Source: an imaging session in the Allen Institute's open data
# Deep visual cortex meets eight new pictures: adaptation that lingers for minutes and is partly lifted by moving the eye

On the day a mouse first saw a new set of photographs, the excitatory cells deep in its primary visual cortex kept a record of what they had recently been shown. A few flashes of a picture removed about two thirds of their response to it. After a run of flashes, recovery took minutes and continued while other pictures came and went. Yet a single eye movement could undo part of the suppression at once, so some of it seems to concern a pattern at a particular place on the retina.

The size of this cortical signal said little about whether the mouse was rewarded. The animal earned water on only 35% of picture changes, but it braked for 93% of those it met while running. The faster it ran, the later it licked, often just past the deadline. The few changes it ran straight past were nearly all changes to the picture that drove these cells hardest.

## The circuit and the experiment

Primary visual cortex (V1) receives the retinal image through the thalamus. Its deep excitatory cells combine thalamic and local input, and send the result to other cortical areas and to subcortical structures that guide movement. This Allen Institute session followed 233 excitatory cells at a depth of 375 micrometres, probably in upper layer 5 or at its border with layer 4. The cells made the calcium indicator GCaMP6f and were imaged 31 times a second in a 141-day-old male mouse.

A photograph flashed for 250 ms every 750 ms, with grey in between. After an unpredictable number of repeats it changed to another of eight, and a lick 150 to 750 ms later earned water. A premature lick postponed the change, as happened on 342 of 626 trials. The mouse had learned this task with different pictures. The hour held 249 changes, 244 of them scored, and 162 skipped flashes. Grey screen came before and after, and a film ended the session. The mouse ran on a disc for 84% of the task, and its median speed was 46 cm/s.

"Response" below means the summed size of calcium events, a stand-in for spiking, in the first 400 ms of a flash. Events exaggerate contrasts because they miss weak firing, so fluorescence is quoted alongside where it matters. "Steady" repeats are the fifth and later flashes of a picture, seen with the eye still. Measurements come from this one session. Findings from other work are attributed, and mechanisms are interpretations.

## 1. Repeats suppress the cells quickly, and recovery takes minutes

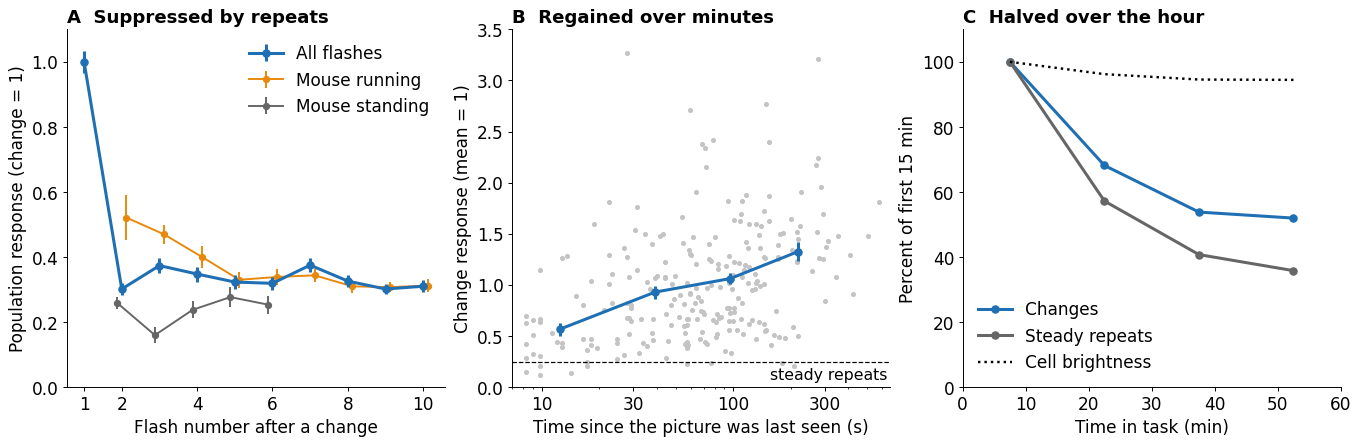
The population response to the second flash of a picture was 30% of the response to the first, and it stayed near a third through the tenth (panel A; error bars in all figures are standard errors). In fluorescence, repeats kept about half. An average change produced events in 38 cells, and an average repeat in 7. Of the 177 cells that responded to pictures, 92% weakened with repetition of their favourite. The median cell kept a fifth of its response, while the most resistant tenth kept more than 80%.

Behaviour sharpens this first drop, because the mouse had usually stopped by the second flash. Over flashes three to five, the cells gave 22% of their change response when it stood and 40% when it ran, with a smaller gap in fluorescence. The 16 second flashes met at a run, mostly of one picture, kept about half. By the fifth flash the response was down to a third even during running, so stopping hastens the fall but does not explain it.

Such fast adaptation is standard in this task. The slow return, after runs of typically 15 flashes, is more surprising (panel B). A picture that came back within 20 seconds evoked 0.57 of the usual change response for that picture and time of session. After 20 to 60 seconds it evoked 0.92, and after more than 150 seconds, 1.32. That is a 2.3-fold range, or 1.8-fold in fluorescence. Responses were still growing among absences longer than a minute (p = 0.002).

The rank correlation between absence and response was 0.40, beyond all of 2,000 shuffles. The trend had the same sign in 129 of the 177 responsive cells. It survived allowance for running speed, pupil size, recent reward and the length of the preceding run of flashes. The wait until a picture's next appearance, which the cortex could not know, predicted nothing.

Because other pictures filled the absences, general fatigue cannot be the cause. The pathway seems to hold separate traces of several pictures at once, erased either by time or by the intervening pictures. Hu and colleagues (2021, PLoS Computational Biology) modelled this task with synapses that weaken with use and recover with a time constant of 1.5 seconds. That could produce the first drop, but it would leave no trace after a minute. A second, much slower process must be present, perhaps slowly recovering synapses or lasting adaptation in the cells each picture recruits. The change response here partly reports how long a picture has been away.

## 2. Responses halve over the first hour with the pictures

Between the first and last quarter of the hour, responses to changes fell to 52% and responses to steady repeats to 36% (panel C above; 43% if repeats around eye movements are included). In fluorescence with the surrounding tissue's signal removed, changes fell to 63% and steady repeats to 41%. Most of the loss came in the first half hour. Thirty-eight cells declined reliably for their favourite picture, and two grew. Pictures stayed away somewhat longer early on, but allowing for that still left the late change response at 62%.

A fading preparation is an unlikely explanation. Cell brightness fell by only 6%, and activity on the grey screen was higher after the task than before it. Repeats matched for speed, pupil size and gaze still fell to 42%. When the film began, the declining cells returned to about the activity level they had shown at the start of the task.

The identity code survived the loss. A readout trained on the first 20 minutes named the picture on 99% of changes in the last 20. Steady repeats also faded more than changes, so changes stood out somewhat more as the hour went on.

Garrett and colleagues (2020, eLife) found that novel pictures recruit more upper-layer cells than familiar ones. Chaloner and Cooke (2022, Frontiers in Cellular Neuroscience) found that layer 4 responses to gratings decline over seconds and minutes, and that this depends on NMDA receptors. This session may show the first hour of such familiarisation in deep cells. With no familiar pictures for comparison, it cannot separate that from a general effect of time on task.

## 3. An eye movement partly revives the response to an old picture

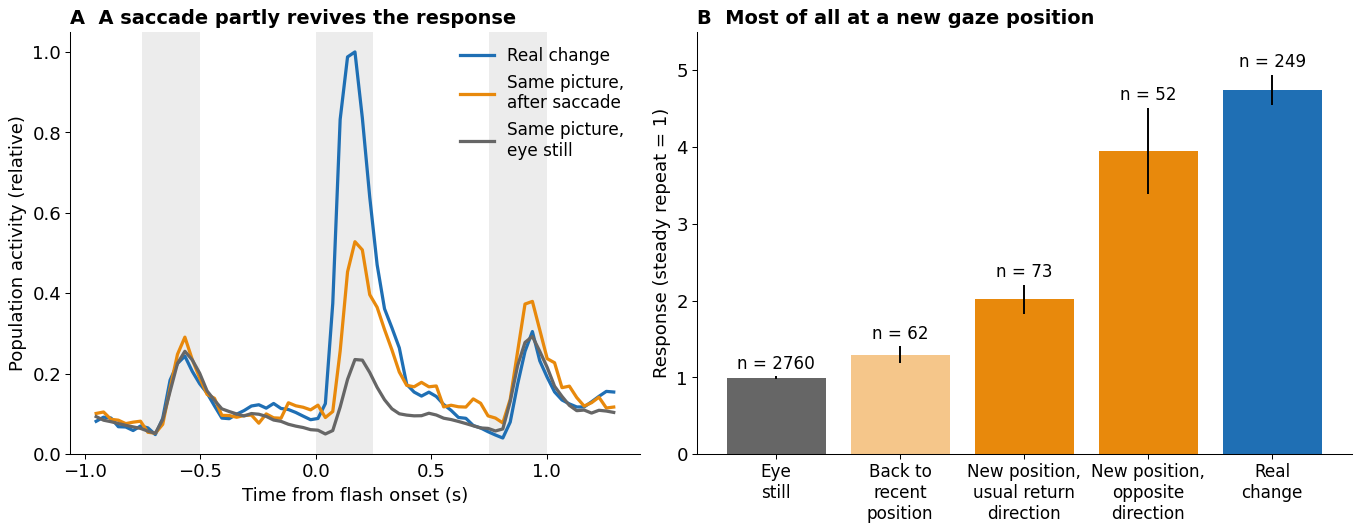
The mouse made more than 400 rapid horizontal eye movements, or saccades, during the task. On 122 occasions an isolated saccade fell in the grey gap between two flashes of the same picture (panel A). The cells then answered the next flash, on average, 2.6 times as strongly as they answered steady repeats of that picture (95% interval 2.1 to 3.1; about twofold in fluorescence). A real change gave 4.7 times on this scale, so a saccade restored about 40% of the lost response. By the following flash the response was back down to 1.5.

Where the eye landed mattered (panel B, which also counts saccades in quick succession). Saccades to a position not used during the last six flashes gave 2.8 times the steady response. Equally large saccades that returned the eye to a recent position gave only 1.3 times. The extra activity also depended on the picture. Cells gained about four times as much when the picture on the screen was their favourite as when it was another.

Saccades often accompanied the start of a run, but flashes matched for speed and acceleration gave only 1.1 times the steady response. V1 is known to receive a non-visual, direction-specific saccade signal from the pulvinar nucleus of the thalamus (Miura and Scanziani, 2022, Nature). Saccades on the blank screen did raise activity here, by about a quarter as much, so such a signal may contribute.

Nearly all returns went in one direction, towards the centre of gaze. Saccades in that direction to a new position gave 2.0, still more than returns (p = 0.01). Those in the opposite direction, which carried the eye far off centre, gave 3.9. Among central landings alone, the advantage of a new position was 1.9 against 1.2, and it was not reliable in fluorescence.

The likeliest mechanism is that a gaze shift slides the picture onto inputs that have not yet adapted, and a return puts it back on those that have. Part of the suppression within a run of flashes would then be tied to retinal position. Whether the minutes-long trace is also tied to it remains open.

A downstream circuit that simply watched these cells for a surge would risk confusing eye movements with changes in the world. The mouse showed little such confusion. While running, it stopped after 10 of 52 repeats that followed a saccade, close to the 15% for ordinary repeats, although the cells' response had doubled.

## 4. The cells signal a change just as well when the lick comes too late

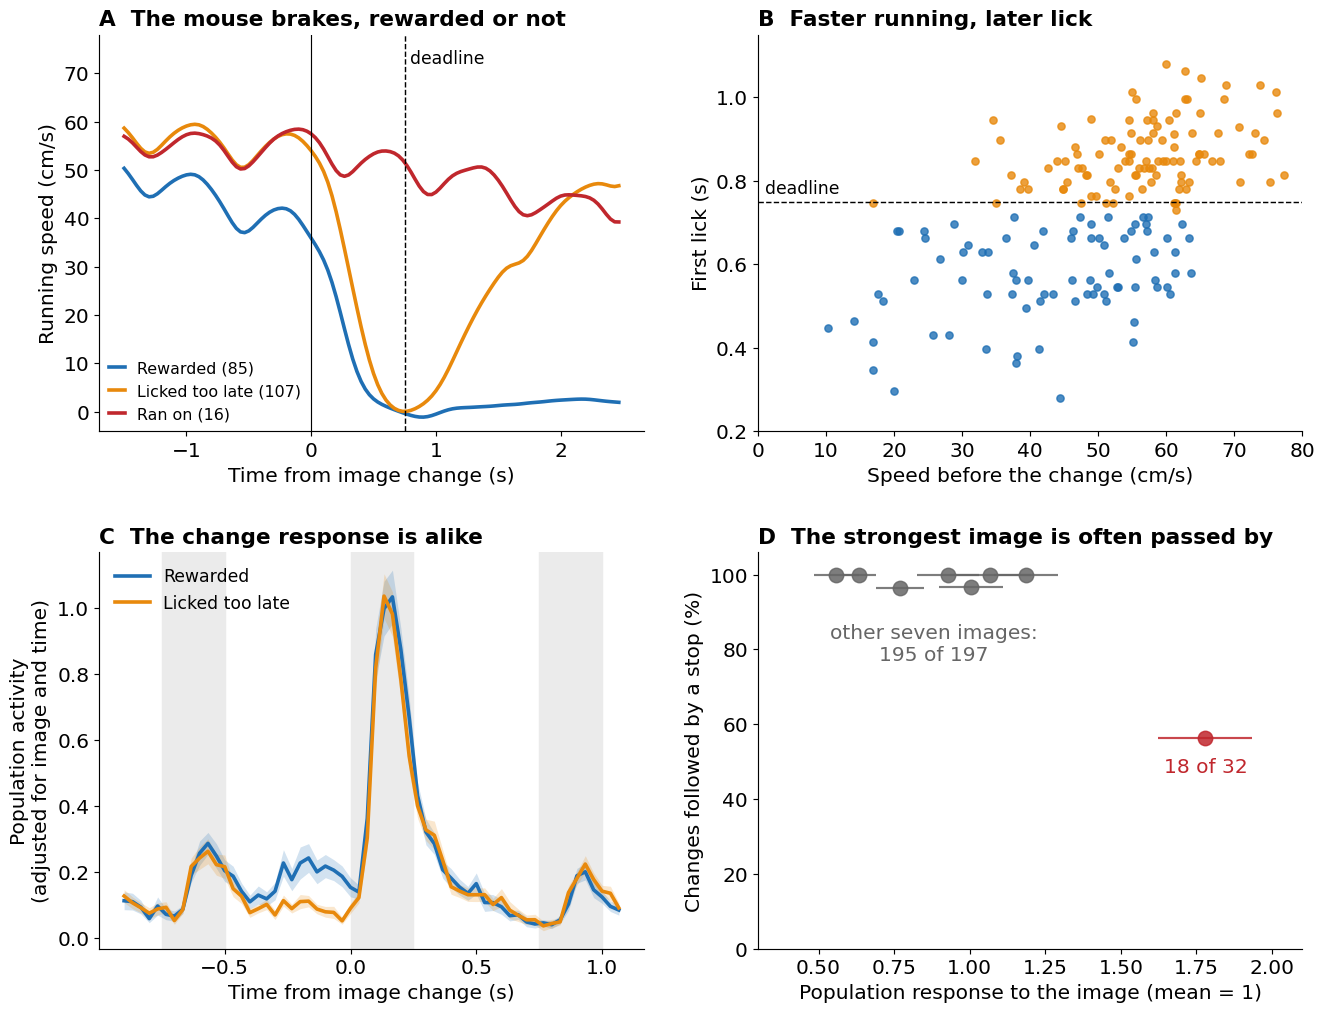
By the task's scoring, the mouse hit 85 changes and missed 159. Its legs gave a different account (panel A). On 213 of the 229 changes that arrived while it ran faster than 20 cm/s, it dropped below a quarter of its speed, typically within 0.41 seconds. It did so on only 3 of 31 sham changes, when the picture stayed the same.

On 107 of the misses it also licked, at a median of 0.85 seconds, just past the deadline. The lick came about 70 ms later for each extra 10 cm/s of running (panel B). The mouse was rewarded on 69% of changes in the slowest quarter of trials and on 7% in the fastest. Stopping time is the obvious explanation, although the mouse may also have slowed when it expected a change.

For a given picture and time of session, the cells responded alike on rewarded and late trials, at 1.04 and 0.98 of the average (p = 0.4; panel C). Without that allowance rewarded trials looked 36% stronger, which could easily be mistaken for a perceptual signal. The rise in fluorescence was actually 13% to 27% smaller on rewarded trials, perhaps because it started from a higher level. With the same allowance, the response pattern across all cells separated held-out rewarded and late trials at chance, scoring about 0.5 on a scale where 1 is perfect. Running speed alone scored 0.79.

The cells did differ before the picture appeared. In the last 300 ms of grey, activity was 2.4 times higher ahead of rewarded licks (p = 0.0003), even allowing for speed, pupil size and brain motion. Six cells, two of them possibly the same neuron, supplied about 60% of the difference, and three of the six also fired when the mouse set off running. They may carry an unmeasured movement or readiness to respond. That remains a guess, since no such difference preceded false licks once speed was taken into account.

## 5. The picture that drives these cells hardest is the one the mouse often passes by

Only 16 changes failed to stop the running mouse, and 14 of them were changes to the same picture. The mouse stopped for 18 of 32 changes to that picture, against 195 of 197 changes to the other seven (panel D above). It stopped for all 31 changes away from it.

Its reaction to this picture was nearly all or none. When it did lick, it licked early, at a median of 0.55 seconds against 0.78 for the others. It therefore earned water on 44% of these changes and on 33% of the rest, so the task's score hides the lapses entirely.

That picture was the best stimulus for this patch of cortex. It evoked 1.8 times the average change response and recruited the most cells, 62. Even when the mouse ran past it, the response was 1.6 times that to the other pictures for which the mouse did stop. The cells identified the picture correctly on 15 of the 16 ignored changes.

The summed activity of this patch therefore cannot by itself trigger the stop. The patch sees only part of the screen, and my guess is that this picture is rich in features there but weak elsewhere. Adaptation may still matter at the margin. Among changes to this picture, the ignored ones followed shorter absences (median 46 against 80 seconds) and evoked responses about a quarter smaller (p = 0.04, but not reliable in fluorescence). They also came at higher running speeds, and the sample is too small to separate these causes.

## 6. The population names the picture within 170 ms

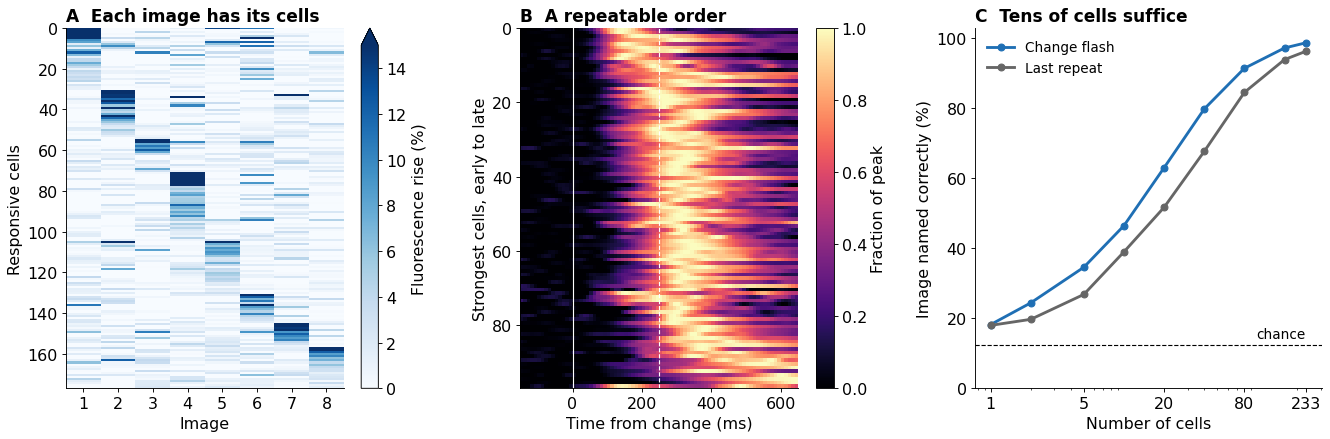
Three quarters of the cells, 177 of 233, responded reliably to at least one picture, and 149 of those responded to only one or two. The responsive share falls to about half if the surrounding tissue's signal is removed more severely. Each picture recruited 11% to 27% of the population (panel A, where the often ignored picture is number 4). Cells 15 to 50 micrometres apart shared a favourite no more often than cells over 200 micrometres apart, at 13% and 14% of pairs.

The cells came on in a repeatable order (panel B, sorted on half the trials and showing the other half). Among the 97 strongest, fluorescence reached half its peak at a median of 175 ms, with the middle 80% spread from about 100 to 260 ms. The order agreed between halves of the trials (correlation 0.78) and partly persisted in adapted repeats (about 0.6). Early cells adapted no more or less than late ones. The spread may reflect direct drive in some cells and slower recurrent drive in others, although firing duration and indicator speed also affect it.

On held-out changes, the full fluorescence response of 10 randomly chosen cells named the picture 47% of the time, where chance is 12.5%. Forty cells reached 80%, 80 cells reached 91%, and the whole population 99% (panel C). The whole population was 56% correct at 100 ms and 95% correct by 170 ms, long before the mouse had stopped. The surrounding glow of axons, dendrites and out-of-focus cells identified the picture just as well. Events alone also did, which argues that the cells carry the code themselves.

Even on the last repeat before a change, the population was 96% correct, and still about 94% without the tenth of cells that best resisted adaptation. Adaptation thus removes much of the activity at little cost to identity, because weakened cells remain informative. Telling a change from the preceding repeat was harder, reaching 82% to 89% with all cells against a chance level of 50%. That fits a change signal whose size varies with picture, recency and gaze. Running was represented more loosely, with the population accounting for 17% to 43% of the variation in speed, depending on the measure of activity.

## 7. A skipped flash leaves the cells quiet, and the next flash fools the mouse

When a flash was omitted, population activity sank to its grey-screen level. Only 2 of the 233 cells ramped up reliably through the gap. Garrett and colleagues likewise found omission responses in under 1% of upper-layer excitatory cells with novel pictures. These deep cells broadcast no general signal that an expected picture is missing.

The flash after the gap evoked 1.7 times the steady response, as expected from partial recovery. The running mouse licked during just 1 of 85 omissions, but it stopped after 46 of 80 of the flashes that followed, compared with 15% of ordinary repeats. The adaptation model of Hu and colleagues predicts this error, because a recovered response resembles a change. However, the cells responded about equally whether or not the mouse stopped, and the larger surge after a saccade seldom stopped it. Whatever fools the animal involves more than the size of this patch's response.

## What the session adds up to

These cells carry two messages. Which cells fire identifies the picture, quickly and stably. How strongly they fire reflects running and how fresh that picture is, over a second, over minutes and perhaps over the hour, and probably in part at its present place on the retina. That makes a useful signal for detecting change, but an ambiguous one, since a skipped flash or a glance also raises it.

All of this comes from exploring one plane in one mouse, without any manipulation of the circuit. The adaptation could arise in these cells or be inherited from earlier stages of vision. The behaviour gives a caution of its own: in this fast-running animal, most scored misses were changes that both the cortex and the mouse had detected.

